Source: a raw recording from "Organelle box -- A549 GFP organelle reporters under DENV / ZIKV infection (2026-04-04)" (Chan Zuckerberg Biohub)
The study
Live human A549 lung adenocarcinoma cells, each well carrying one GFP-tagged organelle marker, were imaged in 3D every 6 h on a spinning-disk confocal, either uninfected or infected with Dengue or Zika virus. For this marker there is one well per condition (8 uninfected, 8 Dengue and 9 Zika fields); fields of one well may overlap and are not independent replicates.

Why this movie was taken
It is one uninfected control field (well C1) in a collection following organelle reporters with and without infection; it was not chosen for what it shows. Left, grey: GFP-tagged NCLN, an endoplasmic reticulum marker, as a maximum projection that may not span the whole cell depth, reduced in size, gamma 0.7, with fixed contrast shared across the set; the brightest parts can saturate. Right, grey: label-free phase reconstructed from brightfield, one plane. Scale 0.352 µm per pixel. Only five frames, at 0, 6, 12, 18 and 24 h after the first, so cells can move, divide or detach unseen between frames. No virus was added to this well. There is no correction for bleaching, drift or focus, and the predicted nucleus and membrane channels are not shown.

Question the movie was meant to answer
Without infection, do the brightness and distribution of the NCLN reporter, and the number, shape and arrangement of the cells, change or stay the same over 24 h?

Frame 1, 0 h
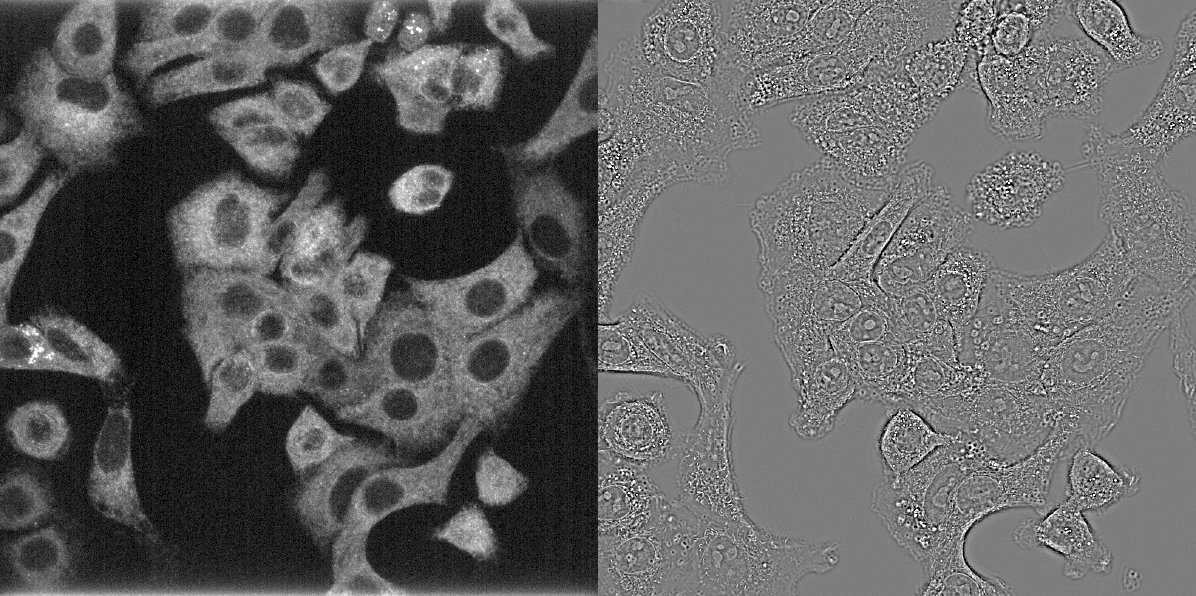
These A549 cells, a lung adenocarcinoma epithelial line, spread and crawl on the substrate, divide, and join into islands. Their endoplasmic reticulum (ER), continuous with the nuclear envelope, makes membrane and secreted proteins. NCLN (nicalin) sits in that membrane; other work places it with NOMO and TMEM147 in a complex beside the Sec61 channel that helps make multi-spanning proteins [PMC7505659]. Dengue and Zika viruses remodel ER membranes to replicate, so this uninfected well asks how much the reporter and the cells change over 24 h without virus.

At the start the culture is subconfluent, with cohesive islands and elongated or isolated cells around open substrate. Most cells look to be in interphase, with intact oval nuclei and nucleoli visible in phase. NCLN fills the cytoplasm as a fine, unresolved haze and is weaker over nuclei, as expected for ER; some nuclei have a brighter rim, consistent with nuclear envelope or dense perinuclear ER. Broad, flat cells are mostly dimmer than compact ones, probably because thicker cells stack more ER in the projection. Thickness may not explain everything: one flat cell at the lower left has a nucleus with nucleoli in phase but almost no NCLN, so it probably expresses little reporter. One compact, bright cell stands alone in a gap; it holds two small round nuclei or nuclear lobes side by side, as in a binucleate or newly divided cell. A few cells carry bright clumps, possibly reporter aggregates or lysosomal material; this marker alone cannot tell.

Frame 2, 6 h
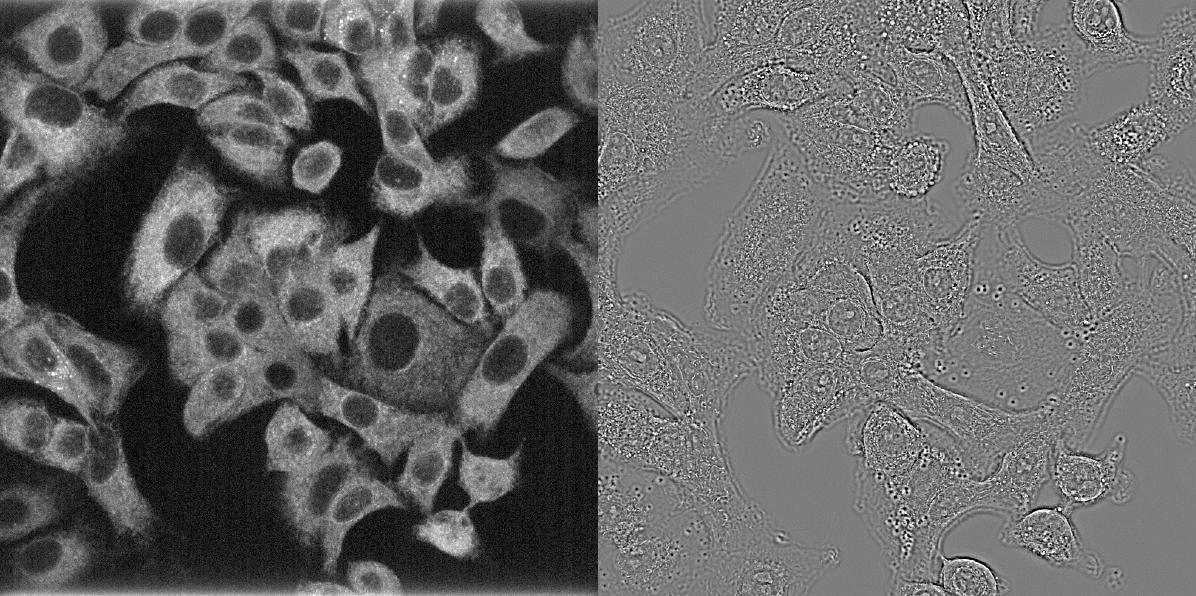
The cells crawl and rearrange, spreading into the open substrate while keeping their ER organisation. A bright cell at the central island's edge has lengthened along the gap and partly drawn away from its neighbours, leaving a dark seam in NCLN. In phase, its margin reaches beyond the reporter, consistent with a thin, probably actin-driven lamella holding little ER. Cells from the upper group now occupy much of the gap where the compact bright cell stood. A compact cell now beside the upper group, about 37 µm away, could be that cell, but it has one oval nucleus rather than two small ones, so the match is doubtful.

More nuclei are in view, and division probably supplied some. A single rounded cell at the left has given way to two smaller cells touching each other, and one cell at the right of the island to two with smaller nuclei. Immigration is still possible, and I see no clear mitotic figure. NCLN still fills the cytoplasm and is weak over nuclei, with no obvious overall change in brightness. In the left-hand pair, the bright clumps have shrunk to small scattered puncta, suggesting dispersal, turnover or movement out of the projected depth. Such clumps can therefore change without virus.

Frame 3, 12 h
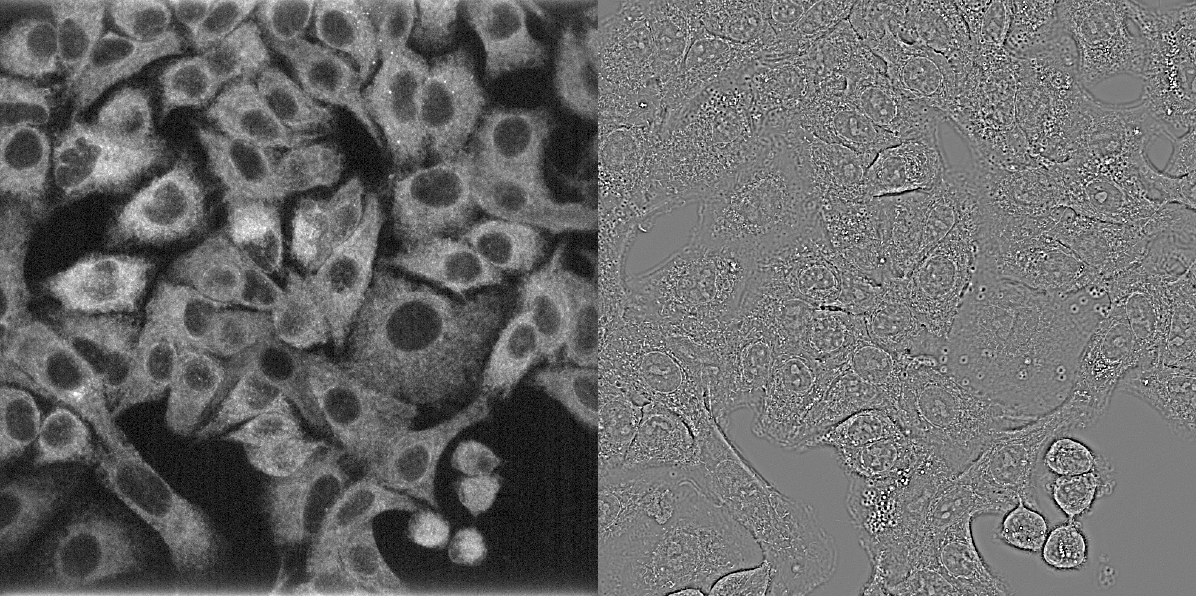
The culture is growing and closing its gaps, most likely by division plus spreading. The large, bright cell at the island's edge is gone, and two smaller cells of similar NCLN brightness lie where it was, probably its daughters. Likewise, two compact cells at the lower right have given way to four smaller rounded ones, as two divisions would produce, and the elongated cell at the island's right edge has become two, though immigration or partial detachment is possible. No clear mitotic figure was caught.

Phase shows thin margins covering more of the left-hand gap than NCLN does, so ER-poor lamellae again seem to extend beyond the ER-rich cell bodies. The broad, dim cell with the large nucleus, still about 18 µm across, persists undivided.

NCLN keeps its cytoplasmic haze and weak nuclei. Of the four rounded cells, the lower two are brightest, much as the compact cells before them were; each holds less total signal than either earlier cell, so thickness is a likelier cause than extra reporter. Two cells in the island hold bright ER mainly on one side of the nucleus, and a cell above the left-hand gap does so beside a deeply lobed nucleus. In the left-hand group a compact clump now sits beside a nucleus, so puncta may gather as well as disperse.

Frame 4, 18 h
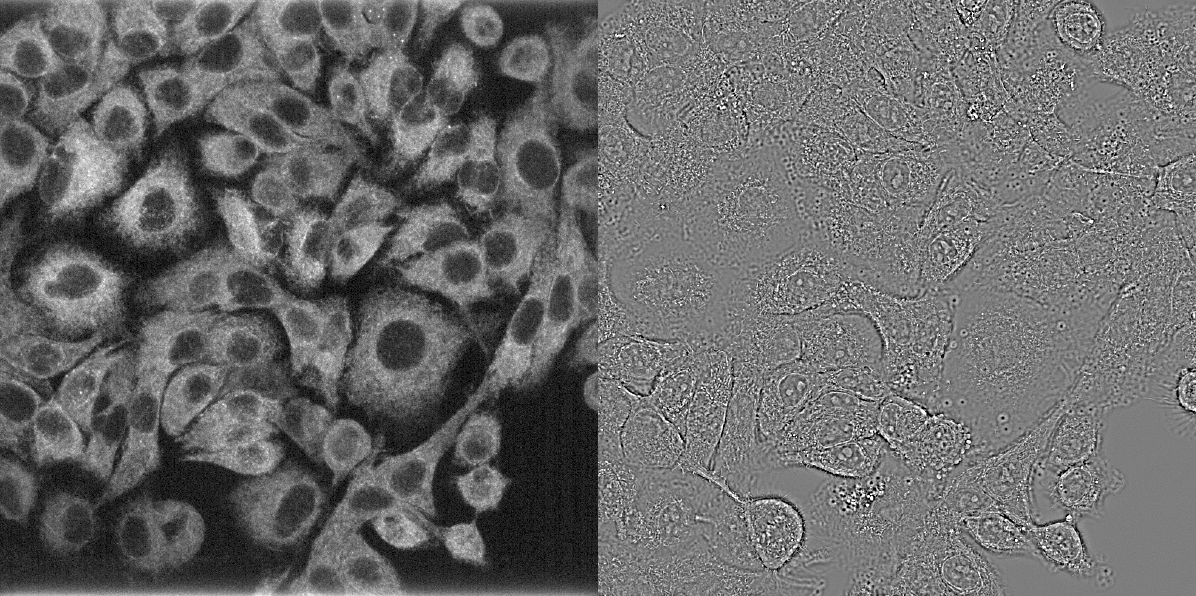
The culture keeps spreading to fill its gaps, while some cells round up or retract. Of the four rounded cells at the lower right, the lower two have become angular and put out processes, while the upper two stay oval but now show clear nuclei. NCLN has dimmed by about a quarter in the upper two and about a tenth in the lower two. That fits daughters re-adhering after division, argues against detachment, and supports thickness as a source of their earlier brightness.

In the left-hand gap, the lower of two cells has broadened, and phase shows thin margins across most of the space. Their NCLN is dense around the nucleus and fades outward, as if the ER follows the advancing edge only partway. At the right, two neighbours have stretched into a long strand reaching the lower group.

The long cell at the lower left is gone; a rounded cell trailing a thin tail may be that cell. The oval nucleus beside it belongs to a flat neighbour. The rounded cell itself shows only a small, wedge-shaped zone without NCLN. That could be a mitotic figure, since ER is cleared from the spindle region in mitotic human cells [PMC9066052], or a folded nucleus; no DNA label decides. Another rounded cell, with a blebbing margin, sits at the island's lower edge. The clump beside a nucleus is now only fine, dimmer puncta. One-sided ER persists in the island, and NCLN shows no culture-wide redistribution.

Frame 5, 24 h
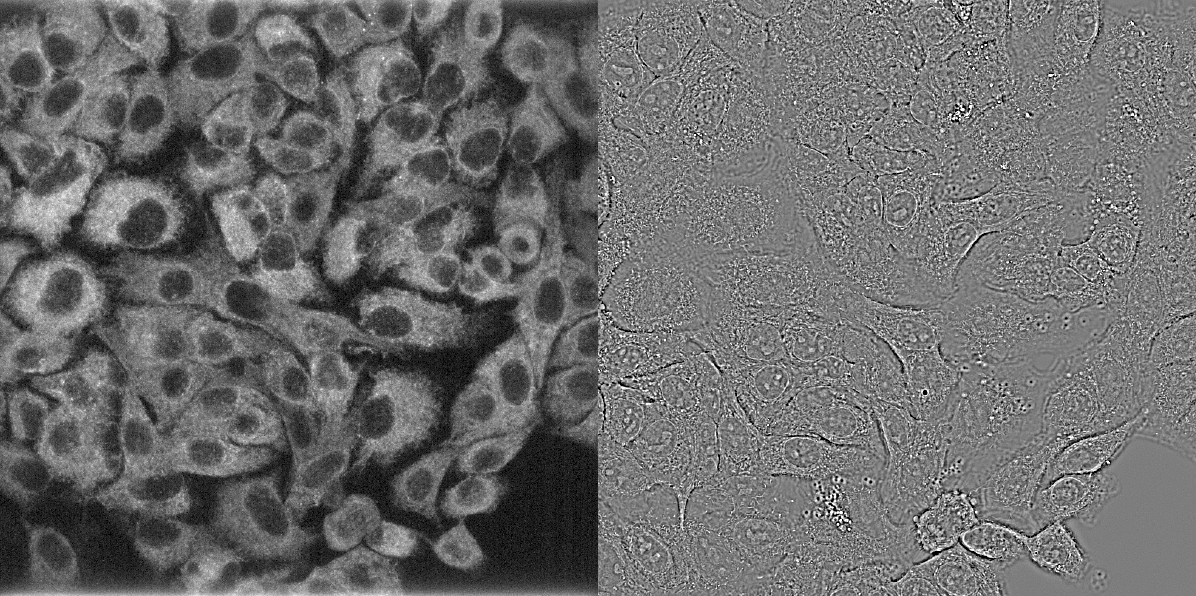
The culture is still growing and packing closer, and the island's cells now press together along narrow seams. The broad, dim cell with the large nucleus is gone. Two smaller cells occupy its place with an open gap in NCLN between them; each nucleus has about half the former projected area, most simply because they are its daughters, though a neighbour could have moved in. The rounded, tailed cell at the lower left has given way to flat cells, consistent with a completed division or with one cell respreading.

In the left-hand gap, the two spread cells hold NCLN that is no brighter at its densest, but the dense zone now reaches farther from the cell centre, as if ER has filled more of the spread cytoplasm. The upper one has shifted its nucleus to one side, with ER massed on the other, probably through polarisation or partial contraction. At the right, the strand has partly condensed into compact cells, though one long, thin cell remains. Of the four lower-right cells, the upper two are now more elongated and spread. A rounded, blebbing cell lies beside them, perhaps the one seen earlier at the island's edge. A small ring-shaped body among small cells at the right could be a rounded or dying cell.

Across 24 h, cell number and arrangement change most: nuclei rise from about 50 to about 90. NCLN remains cytoplasmic, without appreciable overall dimming; its local variation largely follows cell shape without added virus.

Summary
A549 cells grow by spreading, crawling and dividing, and their ER is reshaped with each change of cell form. NCLN, which marks that membrane, stays cytoplasmic and weak over nuclei throughout. At 0 h, islands and isolated cells leave much open substrate. By 6 h, cells crawl and lengthen into the gaps, and two single cells have given way to pairs. At 12 h, small cells lie where larger ones were, including four rounded cells at the lower right, probably daughters. By 18 h those four are dimmer and re-adhering, while NCLN fades outward in two cells in the left-hand gap. At 24 h dense ER reaches farther out in those two without becoming brighter, the island is tightly packed, and two cells with nuclei half as large replace the broad, dim cell, probably its daughters. Open substrate remains at the lower right. One rounded cell at 18 h might be in mitosis, but no mitotic figure is certain, so divisions are inferred from before-and-after frames, and immigration may also have contributed.

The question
Mostly answered for this field. Cell number and arrangement clearly change: nuclei rise from about 50 to about 90 by hand count, and bare substrate in phase falls from about 20% to 3% of the field. Individual cells change shape repeatedly, notably the lower-right cells between 12 and 18 h. NCLN's basic distribution does not change in any of the five frames. Its median brightness inside cells ends within about 2% of the start, whereas two other fields of this well lose about 10% and 16%; bleaching, flattening and focus cannot be separated, so small changes remain unresolved. Single cells do vary: the lower-right cells dim after re-adhering, a flat cell at 0 h has almost no reporter, and puncta come and go. One field cannot represent all uninfected cells, and 6 h gaps hide lineages.

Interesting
1. Thin margins in phase reach beyond NCLN at 6, 12 and 18 h, and at 24 h dense NCLN extends farther out in the left-hand pair, so ER may enter new lamellae late. I am moderately sure of the mismatch, less of its cause, because thin ER may be too faint or outside the projection, and a reporter-poor cell would look similar. Imaging every minute with actin, microtubule and a second ER label, through full depth, would test this.

2. The broad cell keeps a nucleus about 17 to 18 µm across for at least 18 h before two cells replace it, with nuclei of about 120 and 130 µm² against about 240 µm² before. That halving supports division. It could be a polyploid or slow-cycling cell that divides late. Its persistence is fairly secure, its ploidy a guess. DNA quantification, a cell-cycle reporter and imaging every 10 min would decide.

3. A cluster of coarse, high-contrast bodies in phase lies beside the nucleus of one flat lower cell in all five frames. It is smaller at 0 h, denser by 6 h and then steady, with no matching NCLN clumps. They could be lipid droplets, vacuoles or lysosomes; the cell stays spread throughout, so stress is not evident. I am fairly sure of the bodies and of the cell, not of their identity. Lipid, lysosome and viability dyes would identify them.

